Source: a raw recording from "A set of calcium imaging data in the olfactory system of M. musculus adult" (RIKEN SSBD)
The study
Two-photon GCaMP imaging in living adult mice of olfactory sensory neurons and of mitral/tufted cell dendrites in olfactory bulb glomeruli, under controlled nasal airflow. The collection varies airflow rate, odor, dilution, and periodic versus continuous airflow; each movie is one trial.

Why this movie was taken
It is one enanthaldehyde trial (1:100, inferred from the file name) in a tracheotomized mouse with artificial sniffing, one cycle per 0.6 s (inferred). GCaMP3, brighter when calcium rises, is in mitral/tufted cells (dendrites in glomeruli, inferred). Both panels show the same 509 x 509 µm field. Left: gray fluorescence. Right: dF/F against the mean of 48-53 s: black no change, red +30%, yellow +80%, white +150% or more (clipped), blue -25%, cyan -50%. The 88 frames, 0.429 s apart, each a 3-frame running mean, cover 39.9 to 77.3 s of an 81 s recording. Stimulus times are not recorded; odor onset is inferred at about 55 s, and its end is not given. There is no motion or bleaching correction. Single sniffs cannot be resolved; fast flicker or banding may be aliasing.

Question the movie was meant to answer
Does fluorescence change around the odor presentation, and if so where, in which direction and for how long?

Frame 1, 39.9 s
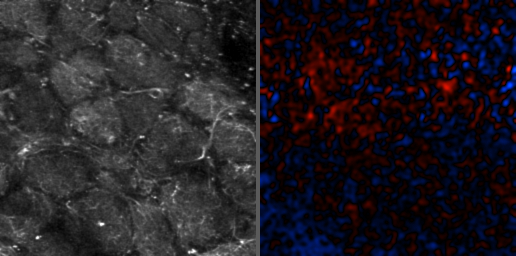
The mitral and tufted cells are at pre-odor baseline, about 15 s before the inferred onset. Their apical dendrites branch into dense tufts, which fill the rounded glomeruli packed across this patch of olfactory bulb. Darker seams between glomeruli probably hold juxtaglomerular cell bodies and vessels, while the bright, thin processes crossing them are probably dendritic shafts or other labelled neurites.

In the mouse, sensory axons carrying the same odorant receptor converge on the same glomeruli and release glutamate onto these tufts, while local interneurons restrain both sides of the synapse. Calcium entering the excited dendrites brightens GCaMP3, so each glomerulus reports the output neurons of one receptor channel. Artificial sniffing drives air through the nose independently of breathing, and airflow alone can excite sensory neurons mechanically. The trial asks which channels enanthaldehyde, a seven-carbon aldehyde, adds to or subtracts from that background.

Resting fluorescence already outlines most glomeruli. A neighbouring group sits modestly above its 48–53 s reference, while tissue at one edge sits slightly below, and no glomerulus stands out sharply. This could be spontaneous or airflow-driven calcium activity, but sniff aliasing or slow tissue drift could produce the same weak, broad pattern.

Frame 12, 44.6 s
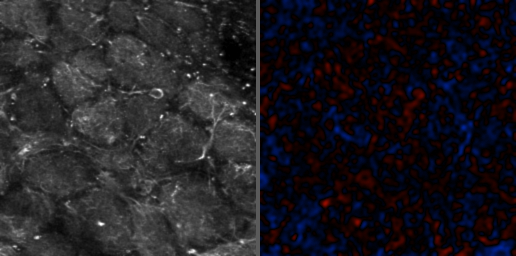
The output neurons stay at pre-odor baseline, and no glomerulus shows a calcium change that lasts. The group that sat above reference at 39.9 s had lost its excess within about a second. Later weak rises and dips come and go in broad bands that cross glomerular borders, whereas dendrites sharing one receptor channel would be expected to change together within their own glomerulus. The branched dendrite beside the glomeruli also flips between slightly above and slightly below reference, as a thin process would if brain pulsation moved it in and out of the focal plane. This makes movement or sniff aliasing the likelier source of the earlier pattern, though weak airflow-driven activity is not excluded.

The small ring at the end of one bright process is clearer now. It is probably a tufted cell body, with GCaMP3 kept out of its nucleus, and the process its dendrite; its clearer outline fits a small focal shift.

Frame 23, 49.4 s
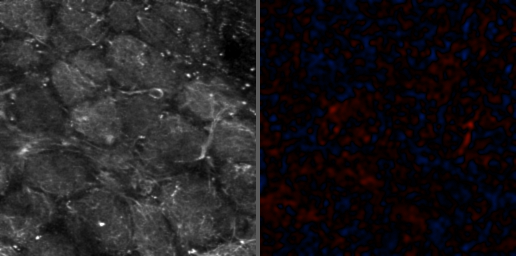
The mitral and tufted cells are still at rest, with no glomerulus holding a change, as expected before odor. One brief dip did roughly fit a single glomerulus: the tuft at the top of the branched dendrite fell about 5–7% below reference around 45.5 s, together with the dendrite, and both had recovered by about 48 s. A passing drop in excitatory drive to that receptor channel could do this, since its output dendrites share the same sensory input. However, a steady bright spot in the same tuft was slightly brighter than usual during the dip and faded as the dendrite rose to about 4% above reference by 49.4 s. The shaft now also looks broader and less sharply split, so a focal shift probably explains much of the change.

A central glomerulus is now faintly above reference, but this is too weak and recent to call a response. The overall quieting says little about the cells, because this moment falls inside the 48–53 s reference window, where differences are smallest by construction.

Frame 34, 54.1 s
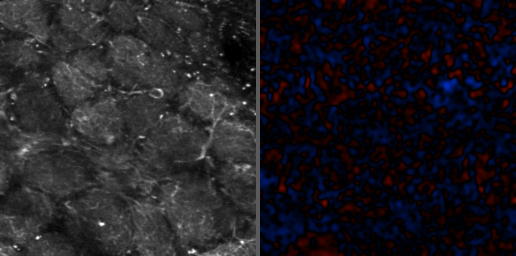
The output neurons are still at pre-odor baseline just before the inferred onset. The central glomerulus that was faintly above reference at 49.4 s had slipped slightly below by 50.2 s, so it was fluctuating rather than responding.

The tuft at the top of the branched dendrite is the least steady. It fell with the dendrite at 50.2 s, rose slightly at 51.1 s while the shaft stayed low, then dipped again at 53.2 s with the shaft near reference. By 54.1 s the dip is concentrated along one edge of the glomerulus. Tuft and shaft therefore need not change together. Fluctuating sensory drive or inhibition from local interneurons could lower dendritic calcium here, but the fork now looks thinner and more clearly split, so focal movement remains at least as likely.

Because similar dips came earlier, this one is poor evidence of odor-evoked suppression. A response to enanthaldehyde should outlast these one- to two-second swings or clearly exceed them.

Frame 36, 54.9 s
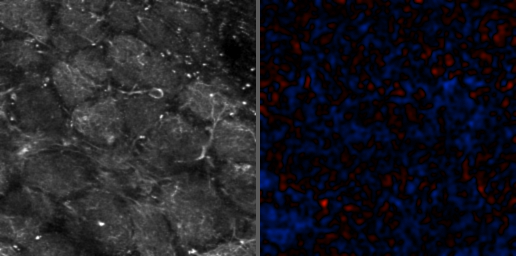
The mitral and tufted cells show no clear enanthaldehyde response yet, at about the inferred onset. The sharpest change, at 54.5 s, was movement: the dendritic shaft and fine neurites level with it gained paired rising and falling edges, as structures shifting sideways do. Calcium entry would instead brighten a whole dendrite or tuft. Most of this pairing had faded by 54.9 s.

The tuft at the top of the branched dendrite stays slightly below reference, but its dip is now weaker and spreads into neighbouring tissue, which makes suppression of that one receptor channel less likely. Glomerular tissue in one corner, far from that dendrite, has darkened steadily over this second. Loss of airflow-driven excitation or inhibition by local interneurons could lower calcium there, but the dip is weak and much of the field is also slightly below reference, so a focal shift remains plausible. Persistence within glomerular borders would favour a neural cause.

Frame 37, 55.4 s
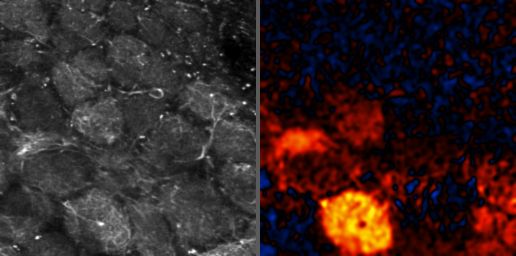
The output neurons now respond to odor: dendritic calcium rises in several receptor channels within one frame step, at the inferred onset. One glomerulus jumps to about 60% above reference, filling its tuft up to its borders, and its fine dendritic branches now stand out in the fluorescence. A brightening bundle of processes reaches about 40–50% at its core, while the glomeruli on either side of it and tissue at the opposite edge rise by roughly 10–20%. Enanthaldehyde probably drives sensory axons that release glutamate onto these tufts, opening glutamate receptors and voltage-gated calcium channels.

These strengths cannot yet be read as receptor affinities. All responders lie on one side of a straight line across the field, and the response grows with distance from it, as expected if the laser scans line by line and calcium began to rise partway through a scan. Frame averaging blurs the rise further.

Movement cannot easily explain the response: the branched dendrite stays put, and the other side of the field remains at baseline. A bright spot inside the strongest glomerulus changes far less, probably because it is saturated or not calcium-sensitive. The corner dip has cleared from most of its glomerulus, but a small patch at the extreme corner has deepened to about −10%.

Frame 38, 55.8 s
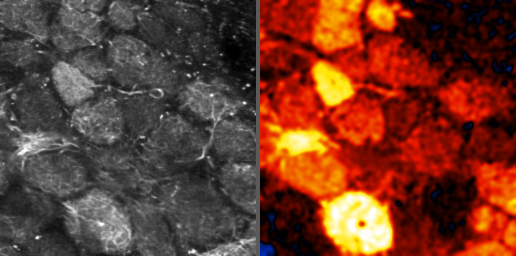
Enanthaldehyde now excites receptor channels across the whole field, and the early responders keep climbing. The strongest glomerulus averages about +120%, with patches beyond the +150% limit, and the core of the process bundle reaches about +100%. A wedge-shaped glomerulus goes from baseline to about +90% in one step, filling evenly to its borders. The process running from it toward the ring-shaped cell body brightens too, to about +30%, as a dendrite of that glomerulus would. The ring itself rises much less, so the process need not belong to that cell, and dark edging suggests some movement.

Several other tufts reach +55–65%, while weaker rises cover most neighbours, including the tuft of the branched dendrite, now about +30%. Broad activation fits a fairly strong odor recruiting lower-affinity receptors, perhaps with out-of-focus neuropil. Tufts that were silent one frame ago across the scan direction have risen together, so odor-driven input probably reached the whole field almost at once. No whole glomerulus is suppressed; only the small corner patch lies below rest, near −15%.

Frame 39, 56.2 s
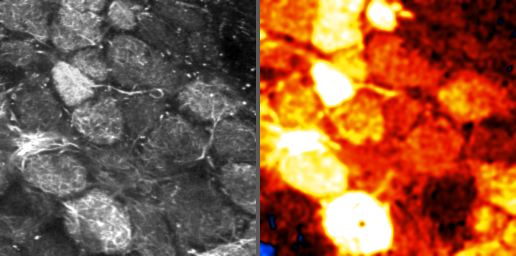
Enanthaldehyde is still driving dendritic calcium up, mostly by strengthening receptor channels already active. The wedge-shaped glomerulus and the core of the bundle reach the +150% limit, the densely branched glomerulus beside the bundle passes +100%, and two glomeruli at the opposite edge reach +125–140%. The branched dendrite's tuft doubles to roughly +55%, brightest on one side, perhaps because more responsive dendrites lie there. Sustained sensory input and GCaMP3's slow kinetics could both contribute, but a three-frame mean also turns an abrupt step into a ramp of about this length.

The response remains selective: one large glomerulus rises less than 10% among active neighbours, so its receptor channel is probably insensitive or its dendrites inhibited. The small corner patch has sunk further, to about −20%, without any excitation first. Tissue there shifts sideways by only about a micrometre, so suppression of a glomerulus cut by the field edge is plausible, though a focal change cannot be ruled out.

The process from the wedge averages about +60%, yet its brightening weakens at the ring, which rises only about 15%. Either calcium rises less or later in that cell body, or the two are not connected.

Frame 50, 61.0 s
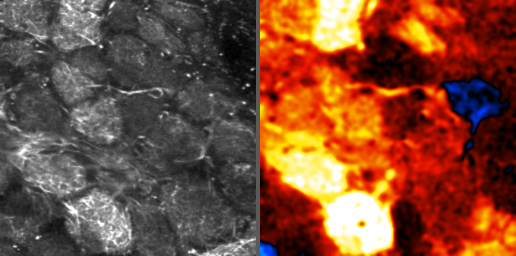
The receptor channels now follow separate time courses, as inhibition or adaptation probably reshapes the initial excitation. Near the 57 s peak almost the whole field is above rest. The small round glomerulus at the edge then collapses first, from the +150% limit to about +20%, and the wedge-shaped one falls to about +60%, while the strongest stays close to its limit. An elongated glomerulus instead climbs slowly, from about +13% at 56.2 s to roughly +70%. A common odor offset alone would not explain this divergence, and the movie does not show whether odor is still present.

The branched dendrite's tuft reverses: it reaches about +80%, returns to baseline just before 60 s, and is now about 12% below rest, with its shaft dimming too. The foot of the same dendrite and a bright spot in the tuft do not dim, so a focal shift is an unlikely cause. Active suppression by periglomerular or other interneurons releasing GABA, or loss of airflow-driven excitation, could do this. In awake mice, odors likewise excite some mitral/tufted glomeruli and suppress others in the same field [PMC11908152].

The corner patch remains depressed at about −24%. The large glomerulus that was probably insensitive at 56.2 s has risen weakly to about +16%, so its channel may respond late.

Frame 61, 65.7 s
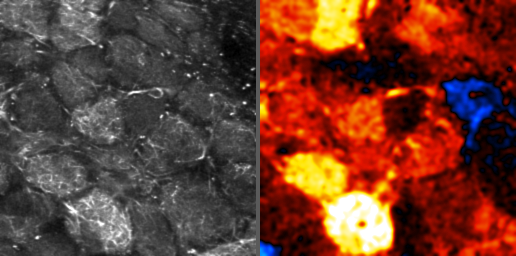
Excitation is now subsiding across the output neurons, at different rates in different channels. The core of the process bundle falls from about +85% to +33% within two seconds and then eases to +20%, and the wedge-shaped glomerulus fades from about +60% to below +20%. Their sensory drive has probably dropped or met stronger inhibition. The densely branched glomerulus instead slips gradually from about +125% to +85%. The strongest sags slowly to about +130% on average, so its filling is now patchy; clipping hid the start of this decline. Such persistence outlasts GCaMP3's own decay, so input or dendritic depolarization probably continues there. Enanthaldehyde may have ended, lingering at the most sensitive receptors, or adaptation may be under way.

The branched dendrite's tuft sinks further, from about −12% to nearly −20%, and its shaft follows, while its foot and the bright spot in the tuft keep their brightness; this supports sustained suppression. The corner patch also stays low, near −28%. A band beside the wedge settles at or slightly below reference, which is too weak to separate from a small focal shift.

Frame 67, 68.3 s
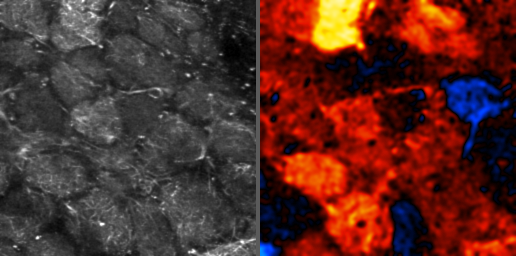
The strongest glomerulus now loses its excitation abruptly. It had sagged slowly to about +125% by 67.0 s, then falls to under +40% by 68.3 s, while the densely branched glomerulus touching it drops from about +80% to +40%. Several more weakly active channels, including the central glomerulus, step down over the same interval. A fall this fast and this shared, after a long decline, fits odor-driven input ending or changing, or self-sustained dendritic depolarization collapsing, better than slow adaptation.

Odor offset alone is not the whole story: as these channels fall, the glomerulus at the opposite edge climbs from about +75% to +93%, and a second elongated glomerulus near it rises from about +35% to +50%. Release from inhibition by the collapsing channels could lift them, though this is a guess. Opposite changes at the same moment are hard to produce by one focal shift.

A glomerulus-sized area beside the strongest slips a few percent below its resting level, perhaps through interneuron inhibition uncovered as excitation fades. The branched dendrite's tuft stays near −20% and the corner patch near −27%, both unaffected by the step. By 68.3 s fine neurites look different and the ring-shaped cell body has dark edging, so focal movement may exaggerate the weakest dips.

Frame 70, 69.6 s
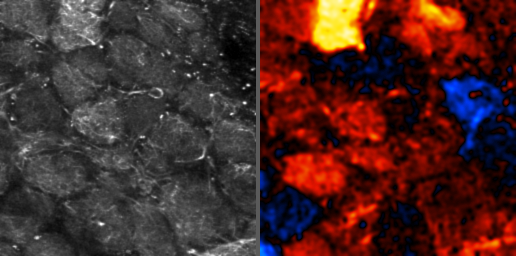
The strongest glomerulus finishes its collapse, dropping from under +40% to about +25% by 68.7 s and then slowing to about +18%. This tail fits calcium clearance, GCaMP3's slow decay and frame averaging after the drive stopped. One oblique strand stays near +40–50%, perhaps a dendrite still depolarized or a neurite moved into focus. The densely branched glomerulus touching it falls to just under +30% in the same first step but then levels off, so its channel probably keeps some residual drive.

At the opposite edge, one glomerulus peaks again at about +105% at 68.7 s and still holds near +100%, and the second elongated glomerulus beside it reaches about +60%. Excitation there is renewed as well as prolonged.

Suppression also shifts. The area beside the strongest breaks up towards baseline by 69.1 s, so its dip has been brief so far. Across the touching glomerulus, a compact area sinks to about 10% below rest within sharp borders, which would fit interneuron inhibition or lost airflow-driven excitation. The branched dendrite's tuft remains near −20% and the corner patch near −25%. By 69.6 s the tuft's dip spreads beyond the shaft while fine neurites look sharper, so focal movement contaminates its edges.

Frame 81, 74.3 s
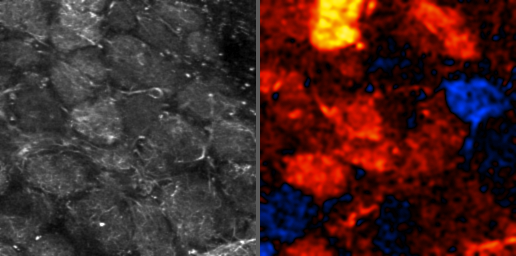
The output neurons have settled into a slow post-response phase in which excitation and suppression persist in separate receptor channels. The glomerulus at the edge that was near +100% eases only to about +75%, too slowly for GCaMP3 decay alone, so a weak, waning input or dendritic depolarization probably continues. The second elongated responder near it fades from about +57% to +32%. The small rounded glomerulus at its end keeps the moderate excitation it has had since the odor response, fluctuating between about +20% and +35% without a clear trend.

The branched dendrite's tuft stays near −20%, now about 15 s below rest, consistent with lasting inhibition or reduced airflow-driven input. The compact area across the densely branched glomerulus also remains about 10% low. The area beside the strongest responder dips again to about −8% from 71.3 to 73.4 s before returning to baseline, so suppression there recurs. The corner patch starts to recover, from about −25% to −15%.

The process near the ring-shaped cell body brightens whenever the branched dendrite's shaft dims, in step with a bright spot in the tuft. That pattern fits brain movement between focal positions rather than calcium, and it changes the shaft by only a few percent around its lasting dip.

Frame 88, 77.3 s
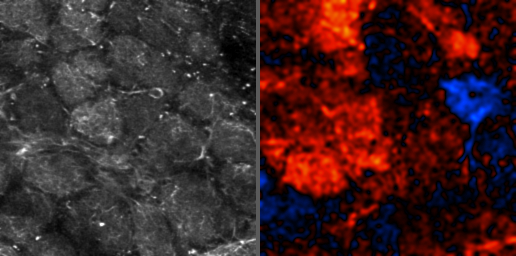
The output neurons are still recovering when the movie ends, about 22 s after the response began. The glomerulus at the edge now falls faster, from about +75% to +36%, mostly after 75.2 s, so its lingering input or dendritic depolarization is probably running down. The second elongated responder fades to a thin strand. The small rounded glomerulus at its end dips to about +20% near 75 s and returns to about +33%, so its drive fluctuates, or focus does.

The branched dendrite's tuft remains near −20% and its shaft below rest, consistent with lasting inhibition or lost airflow-driven input. The corner patch, low since odor onset, returns fully to its resting level, so that decrease was reversible. The compact low area is breaking up towards baseline, while a large glomerulus beside the edge responder shows only scattered, very weak dips.

The densely branched glomerulus, which borders the compact low area, brightens modestly from about +20% to +27% by 77.3 s, and the nearby bundle and wedge rise too. Fine processes there change appearance as well, so renewed excitation is uncertain. Enanthaldehyde thus leaves channel-specific after-effects in both directions, though slow tissue drift could contribute to the weakest.

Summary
In the mouse olfactory bulb, mitral and tufted cells send apical dendrites into glomeruli, where sensory axons sharing one odorant receptor excite them and local interneurons inhibit them. GCaMP3 reports the resulting dendritic calcium, so each glomerulus reads out roughly one receptor channel.

From 39.9 to 54.9 s the output dendrites showed only weak, transient fluctuations, partly from movement. At 55.4 s calcium began to rise, partway through a scan of the field, and by 56.2 s most of the field was active, with several glomeruli at or near the +150% limit. Channels then diverged. A small round glomerulus and the wedge-shaped one faded early, an elongated one rose slowly, and the branched dendrite's tuft swung from about +80% to about 12% below rest by 61 s. The strongest glomerulus sagged slowly to about +125% at 67.0 s, then collapsed within two seconds together with several weaker channels, while a glomerulus at the opposite edge brightened again. At 77.3 s some excitation and suppression remained. Receptor sensitivity, adaptation and inhibition probably shape these differences, but the movie cannot separate them.

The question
Yes: fluorescence changes at the inferred odor onset, and the movie answers where and in which direction clearly, but how long only partly. The quiet frame at 54.1 s against 56.2 s shows a widespread, graded increase, strongest in a subset of glomeruli, with at least one near baseline. Two decreases last: the branched dendrite's tuft and shaft fall after their excitation, to about −20%, and a small patch cut by the field edge falls from onset, to about −27%. Increases lasted from several seconds to more than 20 s. The tuft's decrease lasted at least 17 s and outlived the movie; the edge patch recovered by 77.3 s. Unknown odor offset, clipping, possible focal shifts and a single trial without an odorless control limit claims about duration and odor specificity.

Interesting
1. The branched dendrite's tuft is excited, then suppressed along with its shaft. This could be lasting interneuron inhibition or lost airflow-driven input. I am confident of the decrease, because the dendrite's foot and a bright spot in the tuft keep their brightness, but less sure of its cause. Repeat trials with motion correction, imaging sensory axon calcium and blocking GABA receptors, would separate these.

2. The strongest glomerulus falls abruptly after about 67.0 s, in step with several other channels, while the edge glomerulus rises from about +75% to +105%. A shared change in odor or airflow, or a collapse of self-sustained dendritic depolarization that releases other channels from inhibition, could do this. I am confident of the timing, unsure of the mechanism. Recorded odor valves, varied odor durations and simultaneous axon imaging would test it.

3. The elongated glomerulus, at about +13% at 56.2 s, reaches about +70% by 61.0 s while most others decline. Slow odor arrival, a low-affinity receptor or release from inhibition could delay it. I am moderately confident that the delay is neural. Varying concentration and airflow rate, then blocking inhibition, would distinguish these.

